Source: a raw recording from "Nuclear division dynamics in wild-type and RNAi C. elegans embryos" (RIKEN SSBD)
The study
A collection of 3D time-lapse DIC recordings of early C. elegans embryos, either wild type (N2) or with one gene silenced by RNAi, made to measure nuclear division dynamics.

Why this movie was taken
It is one recording of many, not chosen for what it shows, and may be uneventful. It films one embryo after RNAi of hcp-3 (F58A4.3), which from general knowledge encodes a centromeric histone H3 variant (CENP-A). How strongly the gene was silenced is not stated. The imaging is label-free DIC: no fluorescent marker, and grey levels reflect optical relief, not the amount of any molecule. The six panels are six focal planes of the same embryo, 3.5 µm apart, in reading order, so a nucleus can pass from one panel to the next; material between planes may be missed. Scale 0.158 µm per pixel; frames were shrunk, and whether the scale applies before or after is not stated. There are 179 frames, 40 s apart, 0 to 118.7 min; time since fertilisation is not recorded. Anterior is not marked. Each frame was divided by its median brightness, so overall brightness changes between frames mean nothing. 29 frames are missing and are black.

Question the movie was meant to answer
When and where do nuclei divide in an early embryo after hcp-3 RNAi, and how do their number, position and appearance change over time?

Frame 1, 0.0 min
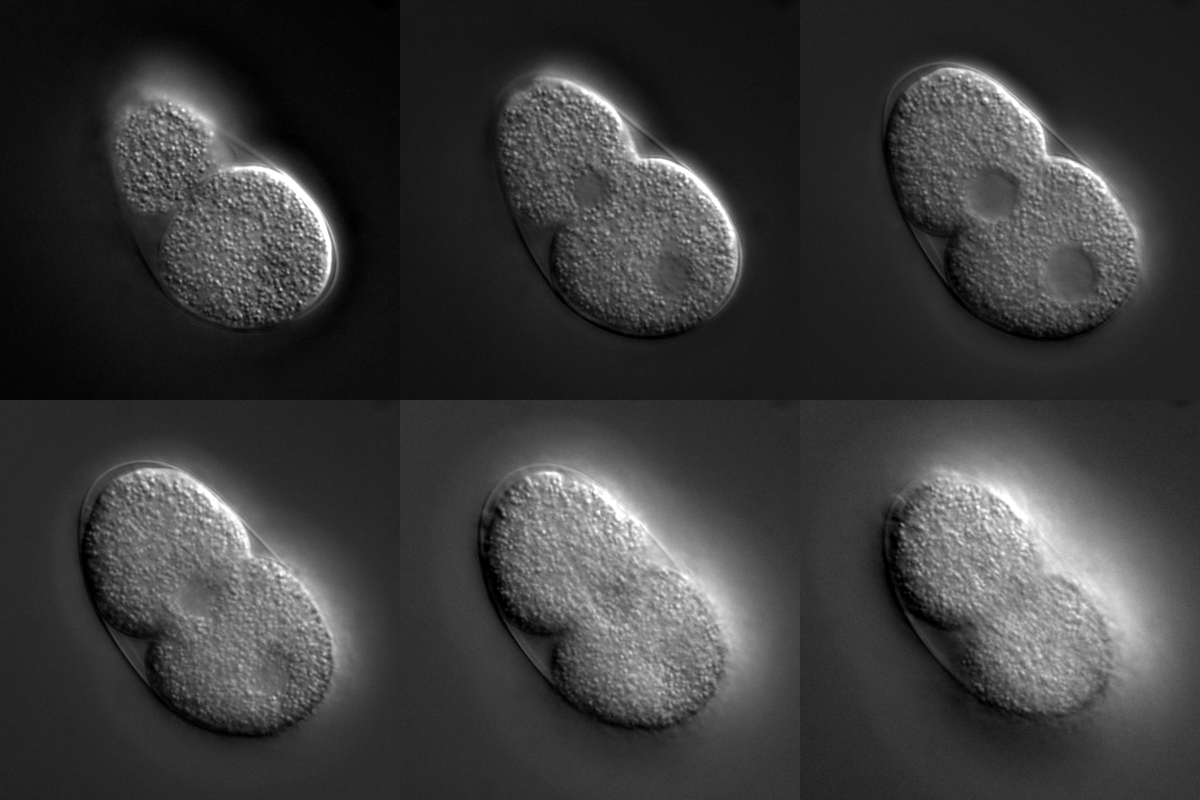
This is an early *C. elegans* embryo inside its eggshell, its cytoplasm packed with yolk granules. Nuclei exclude these granules, so in DIC they appear as smooth, round areas. Normally the oocyte and sperm pronuclei meet, and their chromosomes assemble on a shared spindle. That spindle then divides the zygote unequally into a larger anterior AB and a smaller posterior P1. CENP-A (HCP-3) marks the chromatin where kinetochores assemble; in other studies, embryos depleted of it could not build kinetochores or segregate chromosomes properly, although centrosomes and cytokinesis still worked. This recording probes whether nuclei here divide on time and re-form normally.

The embryo holds two intact, interphase- or prophase-like nuclei, sharpest in the third plane, so no spindle has yet formed. A deep constriction pinches it into two lobes, but granular cytoplasm appears continuous through the neck, with no clear membrane crossing it. I therefore favour a one-cell embryo at pseudocleavage, when cortical actomyosin contraction transiently furrows the zygote. The nucleus beside the neck would be the oocyte pronucleus migrating toward the sperm pronucleus in the other lobe, making that other lobe probably posterior. A two-cell embryo remains possible; pronuclear meeting and furrow relaxation would exclude it.

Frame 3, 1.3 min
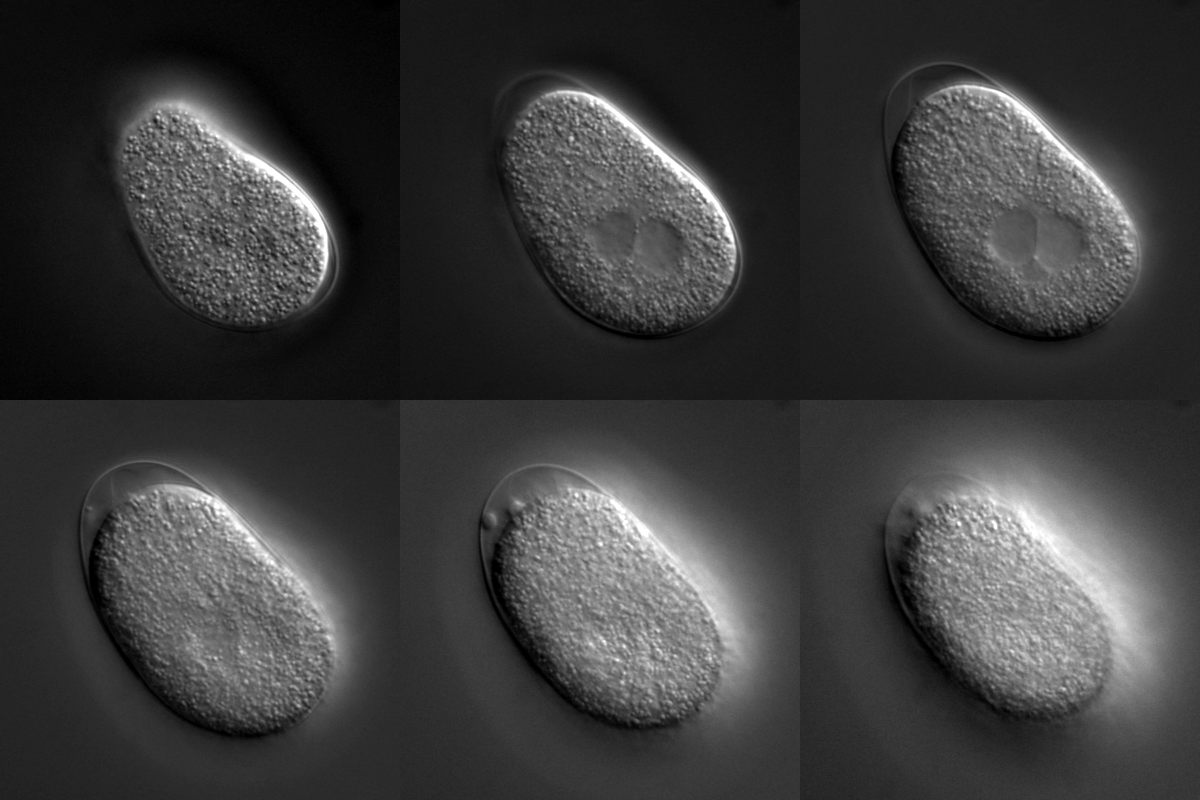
The two pronuclei have met, which confirms a one-cell embryo and the pseudocleavage reading. The maternal pronucleus made most of its approach in the first 40 s, crossing from the neck into the posterior lobe beside the sperm pronucleus, which hardly moved. By now they are pressed flat against each other. In other work, dynein carries the maternal pronucleus along microtubules from the sperm-derived centrosomes, which suits such a fast, one-sided move.

The furrow opened over the same 40 s and is now nearly gone, as expected when cortical actomyosin relaxes. The anterior cytoplasm has drawn back, leaving space under the eggshell; a small body there may be a polar body.

The line joining the pronuclei has tilted away from the long axis, perhaps the first part of the rotation that aligns the centrosomes. None of this requires kinetochores, so normal behaviour here says nothing about CENP-A depletion. Both nuclei remain smooth and granule-free, so no spindle has formed.

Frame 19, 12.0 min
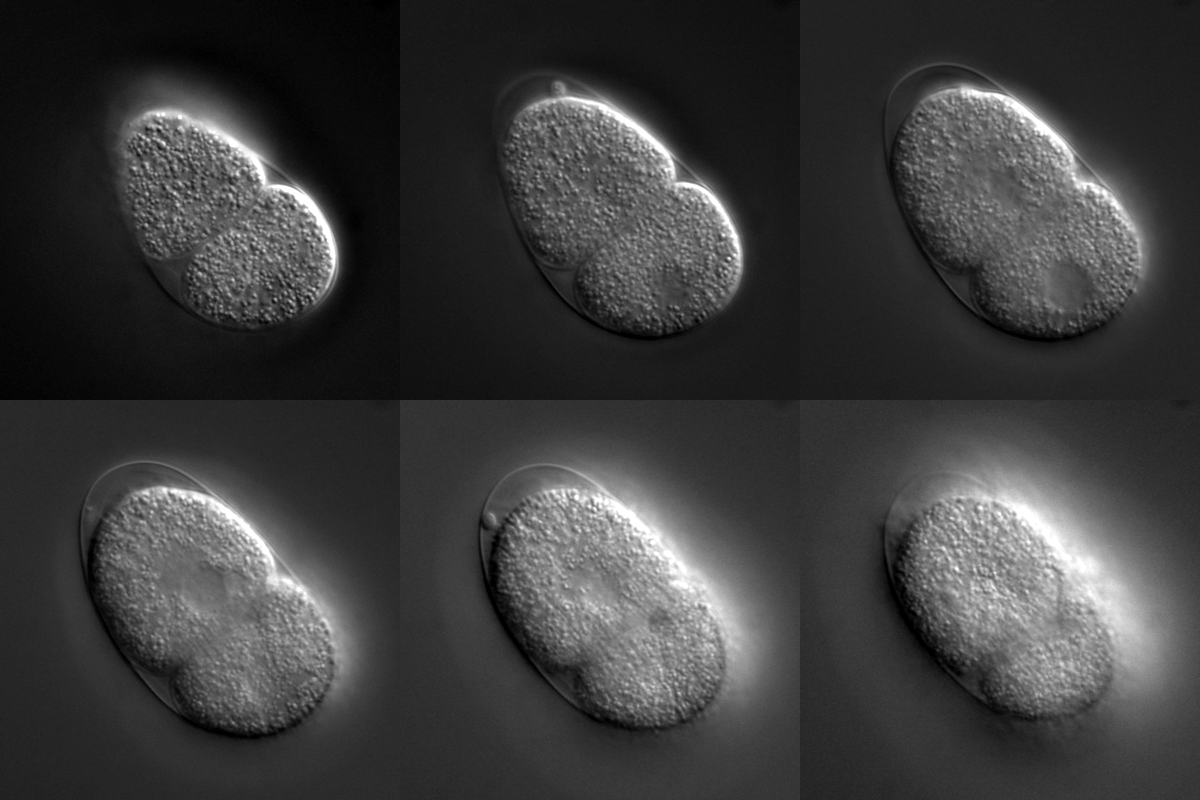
The zygote has completed its first division into a larger AB and smaller P1, so the mitotic and cytokinetic machinery still works. The joined pronuclei moved to the cell centre by 3.3 min and lost their sharp outlines by 4.7 min, consistent with nuclear envelope breakdown. The granule-poor spindle region lay along the long axis, and by 6.7 min the furrow was ingressing, deeper on one side first. The daughters were largely partitioned by 8.7 min. Their unequal sizes support the assigned polarity, probably through stronger cortical pulling on the posterior spindle pole.

By 12.0 min P1 holds a rounded, granule-free area that is probably a re-formed nucleus, while AB has a fainter, less defined one nearer the boundary. This asymmetry may reflect uneven chromatin inheritance, expected without kinetochores, but focal depth or staggered nuclear re-formation could also explain it. DIC does not show chromosomes, and spindle elongation plus cleavage can occur without correct segregation, so normal-looking division does not establish that CENP-A function is intact.

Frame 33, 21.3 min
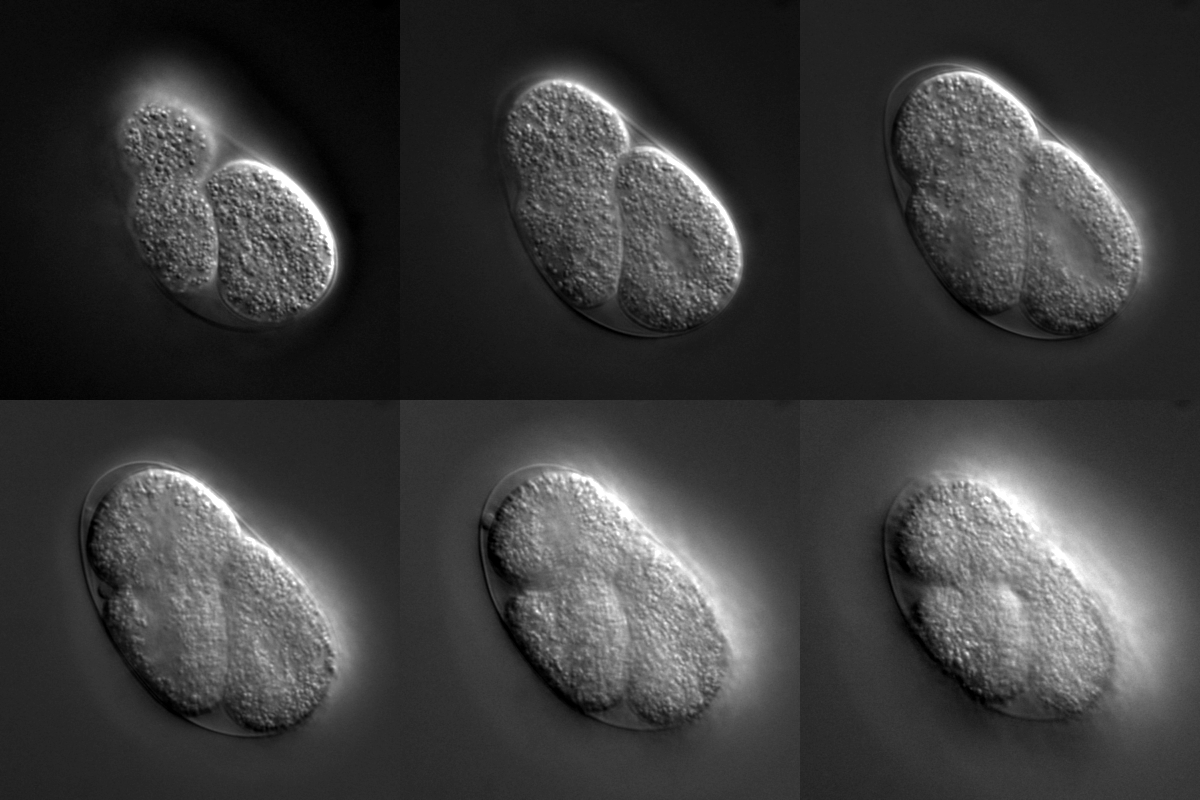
AB is now dividing ahead of P1, so the two lineages retain their normal asynchrony. By 15.3 min each cell held one large, round nucleus. This corrects my suspicion of uneven chromatin inheritance at 12.0 min: staggered nuclear re-formation or focus now explains AB's faint nucleus better, though similar nuclei could still contain unequal chromosome sets.

AB's nucleus was still distinct at 16.7 min but had lost its outline by 20.0 min, consistent with nuclear envelope breakdown and spindle assembly. Within the next 80 s AB elongated and its furrow cut deeply between two daughters, which swung obliquely within the eggshell and tilted the AB-P1 boundary.

P1's nucleus moved from near the cortex toward the cell centre by 20.0 min, then became an elongated granule-poor zone along P1's long axis, probably a forming spindle. In other work, PLK-1 enrichment and larger cell size help AB enter mitosis first. Cleavage remains uninformative about kinetochores; the daughters' nuclei will be a better test.

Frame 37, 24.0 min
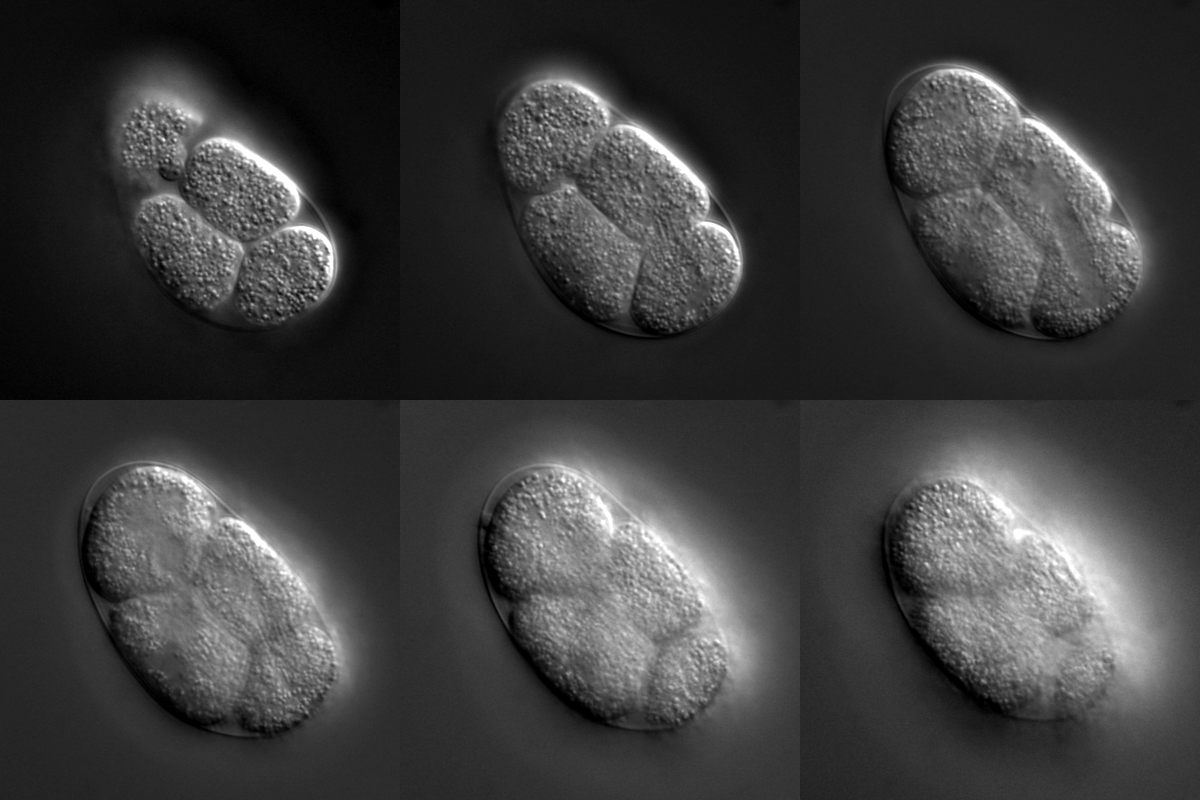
P1 is now cleaving into a larger EMS and a smaller posterior P2, bringing the embryo to a nearly complete four-cell stage. AB finished separating first, with a full boundary between ABa and ABp by 22.7 min. P1 then elongated along its long axis, began to indent on its outer side by 23.3 min, and was cut through in some planes 40 s later. In the third plane a granule-poor tract still runs through the neck, probably the spindle midzone region, so cleavage is not complete at every depth.

P1 furrows roughly 2–3 min after AB. The AB daughters skewed further as P1 lengthened within the confining eggshell: ABp now lies along EMS and touches P2, while ABa meets EMS, the usual rhomboid arrangement. That would place EMS ventrally and ABp dorsally.

Polarity and cytokinesis thus persist. ABa and ABp show only diffuse smooth zones, not clear round nuclei, so chromosome segregation remains untested.

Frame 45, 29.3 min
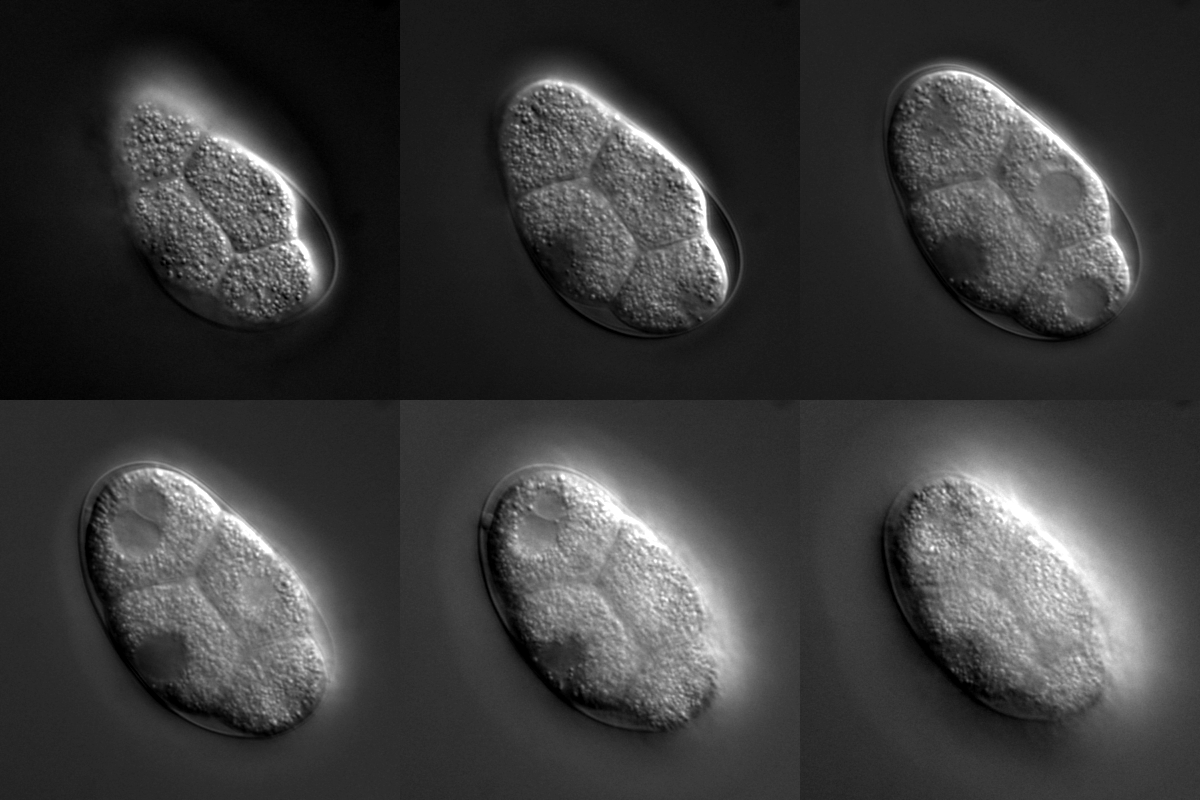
Cytokinesis is now complete in P1, and all four cells have rebuilt nuclei, but ABa gives the first clear sign of abnormal nuclear re-formation. By 25.3 min two separate, rounded, granule-free areas had already formed in ABa, as its nucleus was re-forming; they then swelled and met, so that by 29.3 min two smooth compartments of unequal size lie pressed together in the fourth and fifth planes. A complete boundary separates ABa from ABp, which has its own large nuclear area near the outer cortex, so failed AB cytokinesis is unlikely. Chromosomes that did not gather into one mass at anaphase could be wrapped in separate envelopes, as expected when kinetochores are weak. Because the two areas were apart from the start, a single nucleus that folded later is less likely, though an incorporated polar body could look similar and DIC cannot show the DNA.

P2's nucleus was already recognisable at 26.0 min; EMS's became sharp later. Each shows a single round nucleus, though this does not prove equal chromosome inheritance.

The cells also flattened against one another as mitotic rounding ended, smoothing the ABa–EMS cleft and leaving a space inside the posterior eggshell. Cell adhesion and cortical mechanics therefore appear intact.

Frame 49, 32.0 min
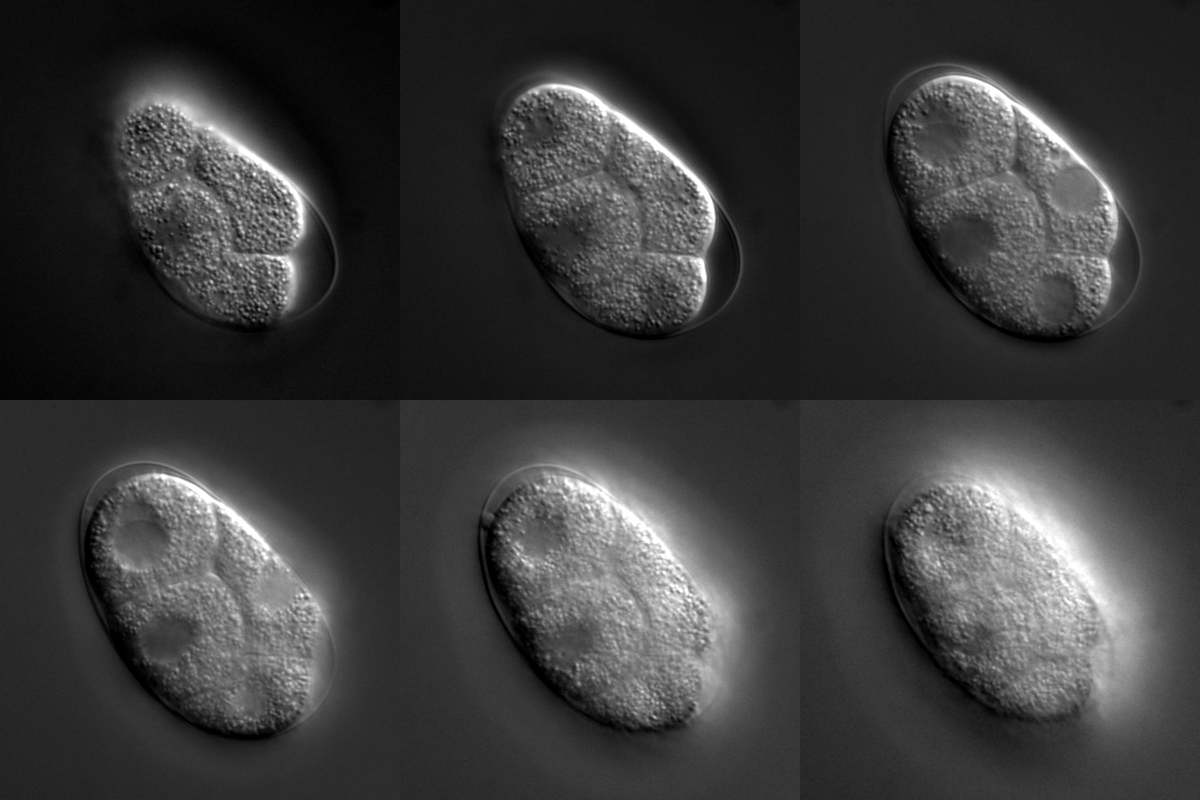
The two AB daughters are probably entering mitosis together, ahead of EMS and P2. In ABa, the partition between the two smooth compartments was crisp at 30.7 min; by 32.0 min the larger compartment dominates several planes, while the smaller one has faded to a shallow cap and the line between them is only faintly visible in the third and fourth planes. The smaller envelope may be breaking down first or merging with its neighbour. This fits two separately wrapped chromatin masses about to share one mitosis, but does not prove them; turning of the pair out of focus could contribute.

ABp's nuclear area moved from beside the outer cortex toward the cell centre, probably carried by its centrosomes during prophase. ABa drew back from the anterior eggshell, and ABp bulged into EMS, bending their shared boundary, as expected if the AB daughters are stiffening and rounding. EMS and P2 keep distinct round nuclei, so the lineage timing difference persists. No furrow has formed; whether the next anaphase is clean remains untested.

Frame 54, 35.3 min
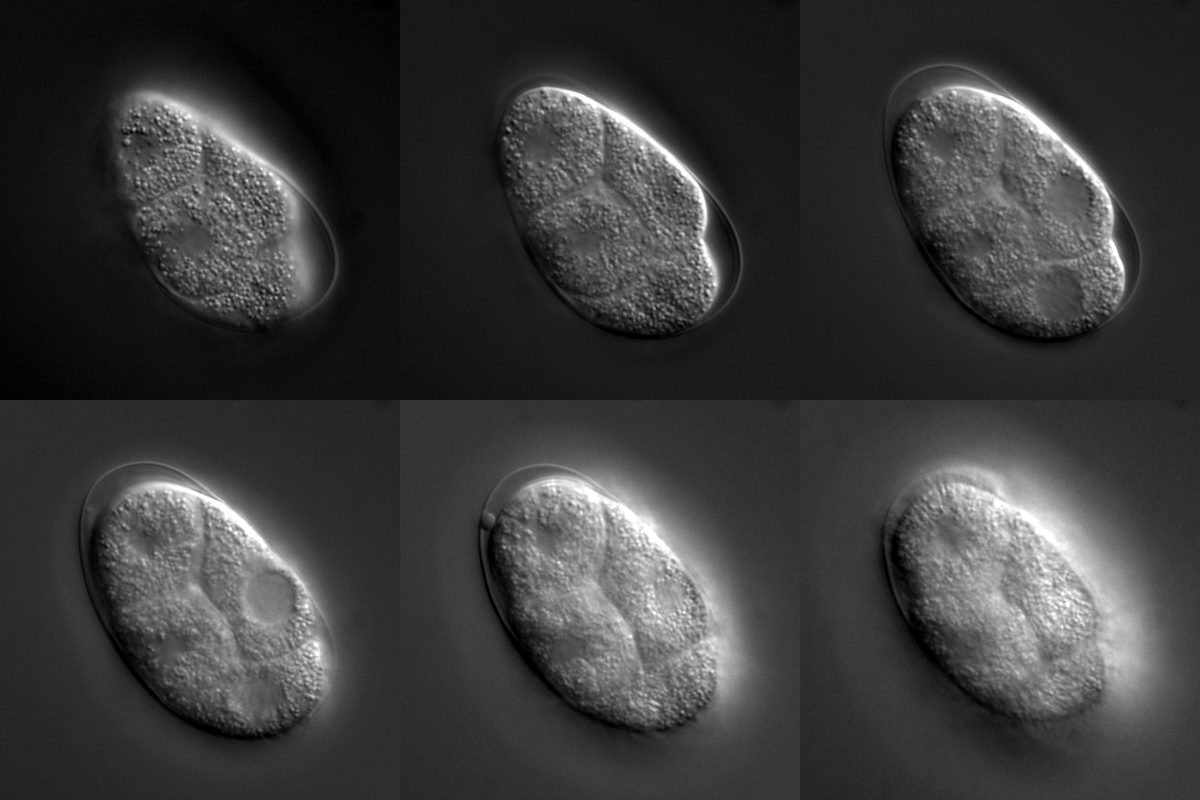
ABa and ABp have entered mitosis together and are probably in anaphase or early cleavage, with their spindles pointing largely through the focal planes. Their smooth nuclear areas were still large at 33.3 min, then shrank and blurred by 34.7 min as granules crowded in, consistent with nuclear envelope breakdown. By 35.3 min both cells narrow in the middle planes, and granule-poor patches appear in the shallowest plane, where ABp had looked mostly granular. In wild-type embryos these two spindles lie roughly left-right, which in this orientation would run along the optical axis. No furrow is visible edge-on, so cleavage is inferred and lagging chromatin between the poles would be hidden.

EMS has stopped being indented by ABp: it rounds up and pushes back, making their boundary angular. Its nucleus moved from the outer cortex toward the cell centre but stays sharply outlined, suggesting prophase centration. P2's nucleus is also intact. The AB-first timing therefore persists, while segregation fidelity awaits the daughters' nuclei.

